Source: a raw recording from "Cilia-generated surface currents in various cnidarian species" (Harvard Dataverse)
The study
The authors filmed live cnidarians of many groups (including corals, anemones, octocorals, hydrozoans, scyphozoans and cubozoans) after applying a concentrated suspension of fluorescent beads, to trace any water movement along the body surface. There are usually three specimens or colonies per species, with no recorded treatments or controls.

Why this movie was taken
It is part of this cross-species survey and shows Stomolophus meleagris, a scyphozoan, specimen #2; probably the small polyp stage, which is inferred. Beads of 63-75 µm were applied at an unrecorded time. It is magnified colour-camera video under red fluorescence lighting. Beads are bright dots, clumps or clouds, or discs when out of focus; tissue and background tints depend on the lighting. Neither tissue stain nor cilia label is recorded. Orientation is unknown, and other objects may be substrate, dish or tools. The black border is the edge of the optics. Scale is roughly 6.4 µm/pixel (inferred). The excerpt covers 1.0-21.0 s of a 29 s video: 300 frames, 0.0667 s apart, one in two kept, shrunk 2.25x. Beads can also move by sinking, leftover flow or animal movement, and can stick in mucus; whole-view shifts and focus or brightness changes can come from camera or operator.

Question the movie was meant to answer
Do beads move along the animal's surface, and if so where, in which direction and how fast?

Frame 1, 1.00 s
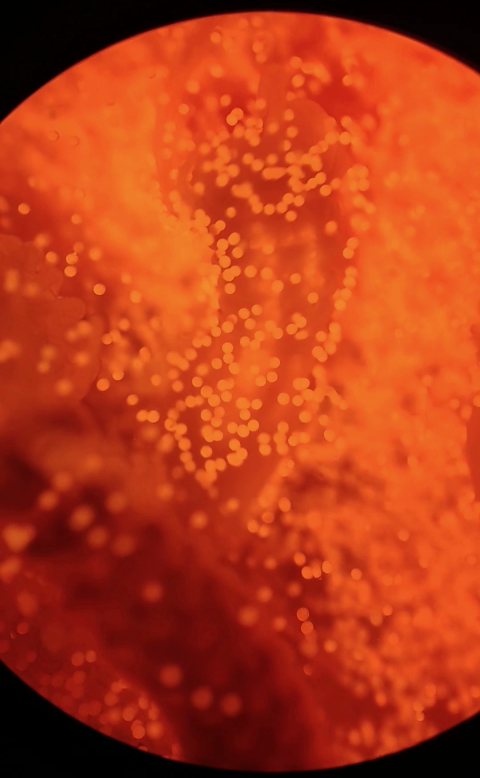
The animal is a cannonball jellyfish, *Stomolophus meleagris*, probably at the polyp (scyphistoma) stage: a soft, two-layered body with a stalk, a cup-shaped calyx, and a mouth ringed by tentacles. In scyphozoan polyps generally, epithelial cells can carry single cilia, gland cells secrete mucus, and muscle in the body wall and tentacles drives bending and contraction. Beating cilia can drag a thin layer of water over the epidermis, bringing food toward the mouth or clearing debris. The beads test whether such transport exists here: ciliary flow should carry neighbouring beads along a consistent path over the tissue, whereas sinking, leftover currents or muscle contraction should move them differently.

At this moment the beads are already on or just above a translucent, tapering body, perhaps 3 mm long by the inferred scale. They crowd its broad end and narrow end and line its margins, so its outline is partly traced by them. That pattern could reflect mucus adhesion, settling into creases, or earlier transport; one frame cannot separate these. The broad end might be the calyx and the narrow end the stalk, but I cannot identify a mouth or tentacles with confidence. Out-of-focus beads around the body lie at other depths and may report bulk water instead of surface flow.

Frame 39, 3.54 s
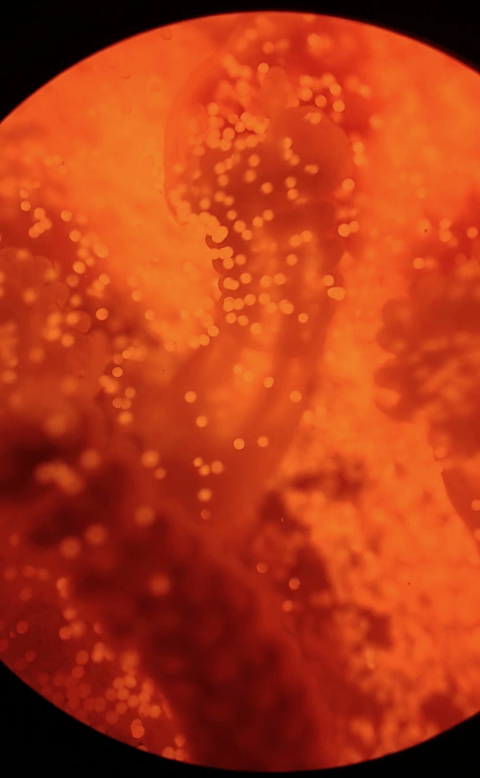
The beads now show transport: most travel over the body from its narrow end toward its broad end, at very roughly half a millimetre per second by the inferred scale. The body outline hardly moves, so neither bending nor a camera shift carries them. The narrow region is left nearly bare, exposing smooth tissue with lengthwise bands, while beads gather toward the far side of the broad end. This weakens mucus adhesion as the main reason for the earlier pattern, although some beads linger along the concave flank, where slower water or mucus may hold them.

Epidermal cilia beating toward the broad end could drive this. However, out-of-focus beads over the neighbouring dark mass drift in a similar direction and slow down, passing one bead that stays put, and a lobed neighbour swings in from the side before nearly stopping by about 2.7 s. A decaying bulk current, or flow stirred by that neighbour, therefore remains plausible. Persistent flow after the neighbour settles would favour cilia.

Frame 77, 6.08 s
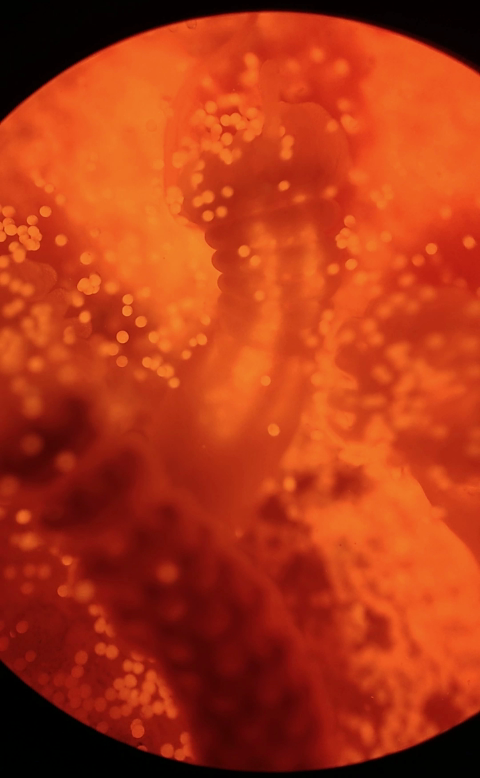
The flow along the polyp persists: beads still climb from the narrow end toward the broad end, now sweeping the stalk almost bare. Single beads cover 0.9-1.4 mm of stalk at 0.4-0.55 mm/s by the inferred scale, as fast as before, while the body barely moves and the clump near the lower substrate stays put. This steadiness favours continuing propulsion, plausibly by epidermal cilia, over a dying current. Off the stalk the motion differs: on the neighbour's side beads come inward with its creeping edge and hardly climb, while those over the opposite lobes rise at only about 0.15 mm/s. The fastest transport therefore belongs to the polyp, although the neighbours may stir water too.

The cleared stalk reveals longitudinal bands, perhaps gastric septa with their muscles, and beneath the broad end a row of evenly spaced bulges, about 0.15 mm apart. These look like strobilation furrows, where a polyp divides into ephyrae; contraction folds are the alternative. Beads still cluster within one side of the broad end, suggesting slower water or mucus retention there; others blur past its far edge, apparently leaving the focal plane.

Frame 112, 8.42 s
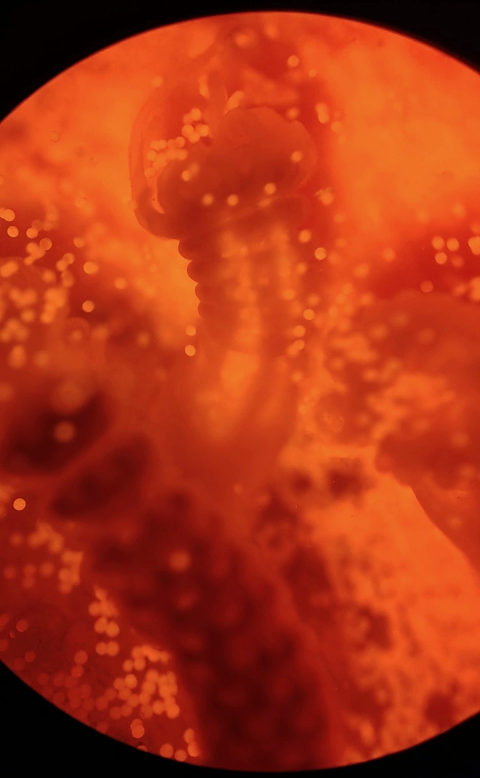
The polyp, quiet until now, bends: between about 8.1 and 8.4 s its upper body swings sideways by roughly 0.2-0.25 mm while the lower stalk moves only about 0.06 mm, and the long, translucent tentacle flanking the broad end is carried over with it. Fixed surroundings rule out a camera shift. A displacement this fast and local probably reflects muscle contraction in the body wall, although a push of water could contribute.

Before the bend, beads were still climbing the stalk and entering the broad end, where they gathered beside the tentacles, so the bend did not cause that transport. Ciliary delivery toward an oral chamber fits, but is unproven. Two beads on the concave flank barely advance, then shift with the stalk, suggesting mucus adhesion or slow water close to the tissue. From here, bead motion on the upper body includes the animal's own movement.

The scalloped bulges move as part of the body wall and keep their shape through the bend, so they are unlikely to be folds made by it. Strobilation furrows remain the better reading.

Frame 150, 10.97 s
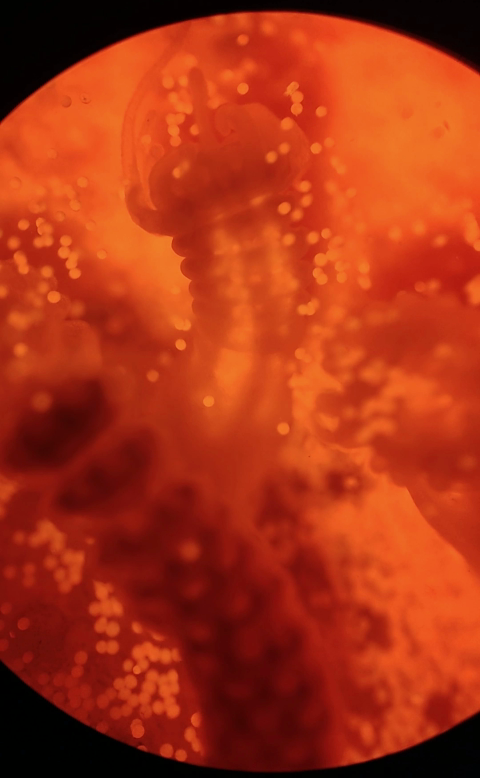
The polyp finishes its bend and then eases back a little: the crown goes a further 0.1 mm or so sideways by about 9.3 s, then returns by roughly half of that, while oralward transport continues. Beads newly reaching the stalk base set off up the stalk at about 0.5-0.6 mm/s. On the concave flank, successive beads follow nearly the same path at about 0.4 mm/s, then slow beside the two lingering beads. Repeated supply along one route suits a ciliary stream with a slow or mucus-coated pocket. Beads well away from the stalk rise the same way at about 0.25 mm/s, however, so the polyp may be entraining surrounding water or sharing a wider current.

The packed beads around the broad end loosen and move oralward, so they were held only temporarily, and capture looks less likely than transport past the crown. They now thin around an upright, finger-like process, probably another tentacle. Beside it is a curled lobe that may be the manubrium, which in Stomolophus polyps is large, flexible and knob-shaped [PMC8445090]. No bead visibly enters a mouth.

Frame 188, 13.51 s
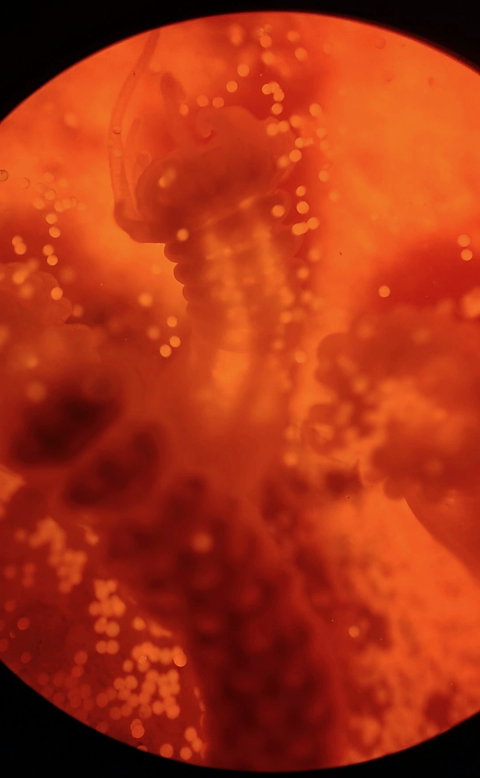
The polyp keeps transporting beads oralward, and this interval gives the cleanest case so far. One sharp bead crosses the face of the stalk from near the base to just under the crown, about 1.1 mm, at a nearly constant 0.4 mm/s after a faster start near 0.6 mm/s. It passes two lingering flank beads that move only as the bending tissue moves. Such a contrast over short distances fits a thin epidermal stream driven by cilia, with slower or mucus-held water in the concavity, though entrained water is not excluded.

The polyp also bends further: between about 11.4 and 11.8 s the crown and upright tentacle step roughly 0.1 mm toward the concave side, then hold, probably through renewed muscle contraction.

Beads around that tentacle disperse, while others rounding the far flank appear to turn across the oral end toward it and the curled lobe. This could bring particles near the mouth, but none visibly enters. A bright pair on the crown moves with the tissue, so it is probably stuck there or inside.

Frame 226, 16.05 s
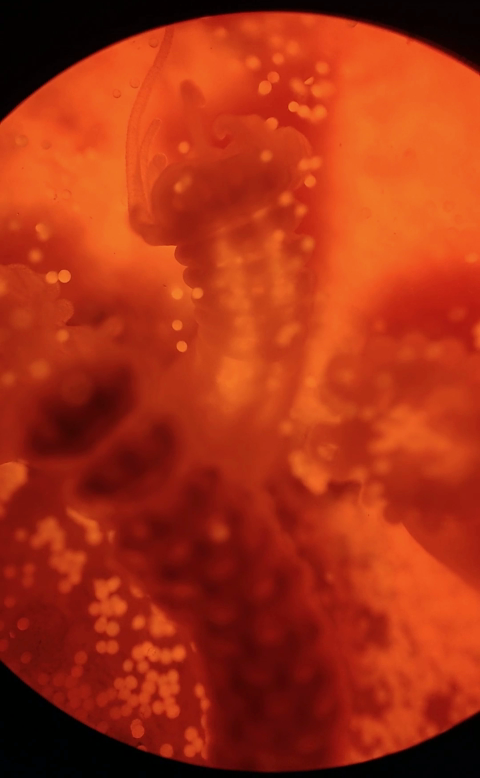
The polyp's oralward transport continues while the neighbour moves in and backs off. The neighbour's lobes close against the stalk base by about 14.8-15.2 s, then partly withdraw, perhaps by muscular contraction. Beads leave that narrowing gap and still curve onto the stalk at roughly 0.3 mm/s, with no visible reversal. This weakens the idea that the neighbour's movement pumps the flow, though its own cilia could contribute.

On the concave flank, a newly arrived bead climbs about 0.9 mm at 0.45 mm/s, passing the lingering pair. Both of those shift sideways with the tissue and do not climb, as expected for mucus adhesion or slow water close to the epidermis. Bead supply along the far flank is thinning, and those past the crown disperse; no ingestion is visible.

The polyp begins to straighten: its crown drifts back by about 0.1 mm, roughly twice as far as the lower stalk, so muscle relaxation is likely. The dark column leans the same way, 0.12 mm at its upper end and less lower down, while the lower bead clump stays fixed. Part of the polyp's shift may therefore be passive carriage by that moving neighbour.

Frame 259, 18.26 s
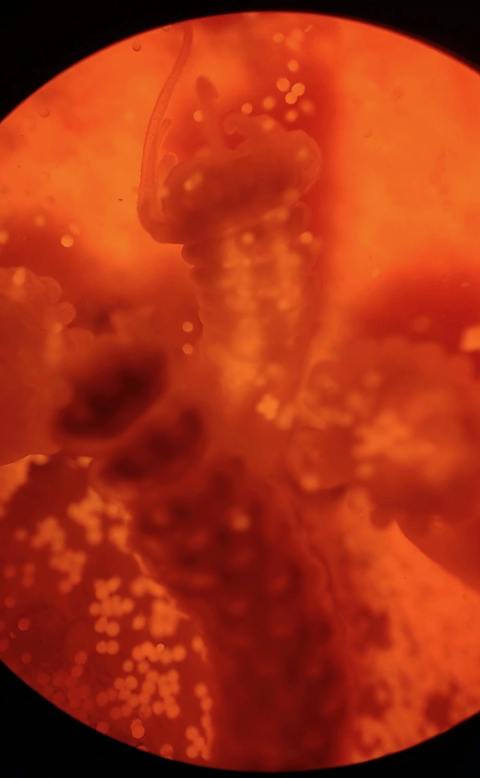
The polyp's oralward stream now loads a whole clump of beads. The cluster in the gap beside the neighbour travels about 0.5 mm onto the stalk base at roughly 0.25 mm/s and stays together, so mucus may bind it. It moves inward while the polyp shifts the opposite way, so tissue displacement cannot be carrying it. A single bead ahead climbs the far flank by about 0.75 mm at a nearly constant 0.45 mm/s. The clump's slower pace could reflect mucus drag, contact with tissue or its place at the stream's edge.

On the concave flank, the upper two beads leave toward the crown, while the lower two hardly advance and drift sideways with the body. Retention there is therefore local to one spot beside the tissue.

The dark lobes and the column's upper end move 0.15-0.2 mm toward the polyp, the lower column about half that, and the crown only about 0.06 mm; the lower bead clump stays fixed. The column is thus leaning as a flexible body, probably a neighbouring animal, rather than carrying everything on a shifting support. The polyp's smaller shift continues its slow straightening, or reflects a gentle push. Such sustained transport supports cilia, but shared flow remains possible.

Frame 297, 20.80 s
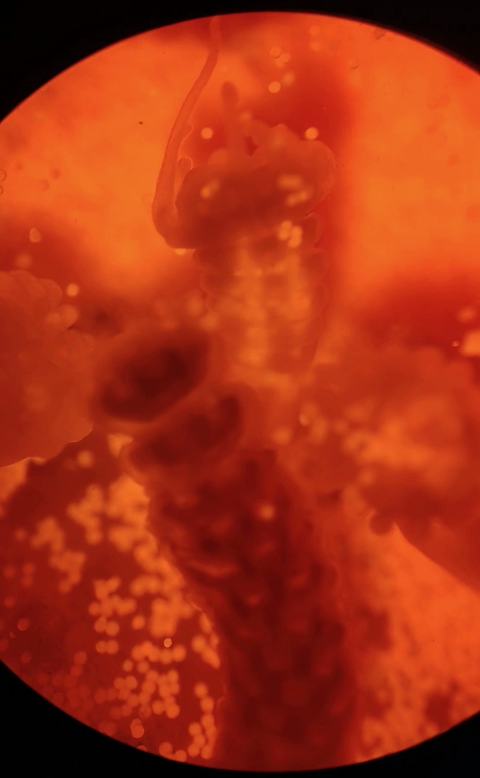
The polyp's oralward stream carries the loaded clump most of the length of the stalk, from base to just beneath the crown: about 1.1 mm at roughly 0.45 mm/s. Its four beads travel together but rearrange on the way, loosening near 20 s and closing up again, so any mucus between them is pliant or absent. They now match the pace of single beads. Mucus drag therefore did not limit the clump; its slower start more likely reflected weak flow or contact in the gap beside the neighbour.

On the concave flank the stream passes the lingering pair again: a newly arrived bead climbs beside them to the crown's underside between about 18.5 and 20.2 s, and a second follows a second later. The upper member of the pair stays in place until it fades from view near 20 s. The lower fades by about 19.2 s and could be the second climber, but release is not clearly seen. The dark lobes meanwhile shift about 0.3 mm toward that flank, while the crown shifts only about 0.1 mm, so this geometry may hide the pair or alter the sheltered water.

Climbing at right angles to that displacement, the beads are not being carried by it. About 20 s of persistent transport favours epidermal cilia over decaying flow, but no ciliary beat or ingestion is visible.

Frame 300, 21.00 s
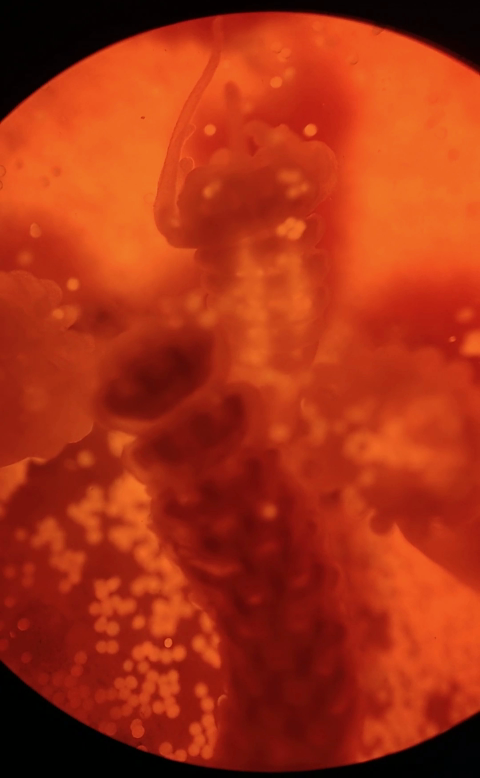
The polyp's oralward stream is still running as the excerpt ends, though only 0.2 s has passed. Beneath the crown, the loaded clump advances a few hundredths of a millimetre and packs tighter as its trailing bead closes on the others. The leaders are therefore probably slowing at the crown's overhang, through contact, mucus or weaker flow there. A bead at the underside of the crown beside the long tentacle disappears from view, perhaps passing behind tissue or out of focus; this is not evidence of capture.

Two beads beyond the oral end move farther from it at roughly 0.15 mm/s while edging closer together. The dark lobes shift about 0.02-0.03 mm and the polyp's crown somewhat less, continuing the neighbour's lean, while the lower bead clump stays fixed.

Overall, the movie shows sustained base-to-crown transport, commonly 0.3-0.5 mm/s on the stalk and slower past the crown. Cilia on black coral epidermis drive near-surface flow at similar mean speeds, about 0.27-0.34 mm/s [PMC13319206], so the rate is plausible for cilia. Ciliary propulsion is the best-fitting explanation; a single shared current fits poorly, because the fast stream is confined to the polyp while beads below it lie still, but flow from neighbouring animals is not excluded.

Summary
The body, very probably a polyp beginning to strobilate, combines a persistent surface current with intermittent muscular movement. At 1.0 s beads crowd its surface. By 3.5 s most are moving from the narrow base toward the broad crown, and by 6.1 s the stalk is nearly bare. Transport continues to 21 s, usually at 0.3-0.5 mm/s on the stalk by the inferred scale and slower past the crown. Epidermal cilia are the likeliest motor; mucus may bind some beads.

The body bends quickly from 8.1 s and again, less, at 11.4-11.8 s, probably by muscle contraction, moving the crown about 0.3 mm in all. From 13.5 s the crown drifts most of the way back, while a dark column with lobes leans toward the polyp. Beads gathered at the crown loosen by 11 s, and many disperse beyond it. A lobed neighbour closes on the base around 15 s without reversing the flow. At 18-21 s a bead clump climbs to the crown's underside. No bead visibly enters a mouth.

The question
Partly answered. Beads do move along the body, from base to crown over the stalk face and both flanks, mostly at 0.3-0.5 mm/s. The 1.0 and 6.08 s frames show the stalk clearing. Tracking up to 13.5 s gives the cleanest single path, about 1.1 mm at 0.4-0.6 mm/s, and 18.26 to 21.00 s shows the clump's climb. Direction stays consistent through bending and straightening, so body movement cannot explain it. The stream is local: beads on the lower substrate lie still. Two other specimens show the same base-to-crown transport along their own axes among resting beads, which argues against one chance current.

The cause is less certain: beads away from the body sometimes rise too, neighbours may add flow, and there is no control without beating cilia. Speeds depend on an inferred scale, and "oralward" assumes the crown bears the mouth.

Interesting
1. The surface stream carries a four-bead clump as fast as single beads (about 0.45 mm/s after a slow start). Mucus-bound food might travel equally well. I am confident of the motion, less so of the mucus, because the beads rearrange as they climb. Staining mucus and comparing single beads with clumps would test this.

2. The concave flank holds two beads for about 10 s while others climb past. The pair moves only with the tissue, which suggests weak mucus adhesion or a sheltered pocket. They fade from view as the dark lobes close in, so release was not clearly seen. Mapping flow with smaller tracers around straight and bent bodies would separate these.

3. The upper stalk carries evenly spaced bulges, about 0.15 mm apart, on both flanks and with lines crossing the face, unchanged by bending, and the crown shows only a few tentacles. Stomolophus polyps normally have 16 and strobilate into one to three ephyrae, while in a related rhizostome the furrows form from the top down as tentacles are resorbed [PMC8445090]. Smooth-bodied, many-tentacled polyps in the other specimens fit an unstrobilated stage. I am fairly confident this is an early strobila, although there seem to be more furrows than three. Filming over days to see ephyrae released would decide.

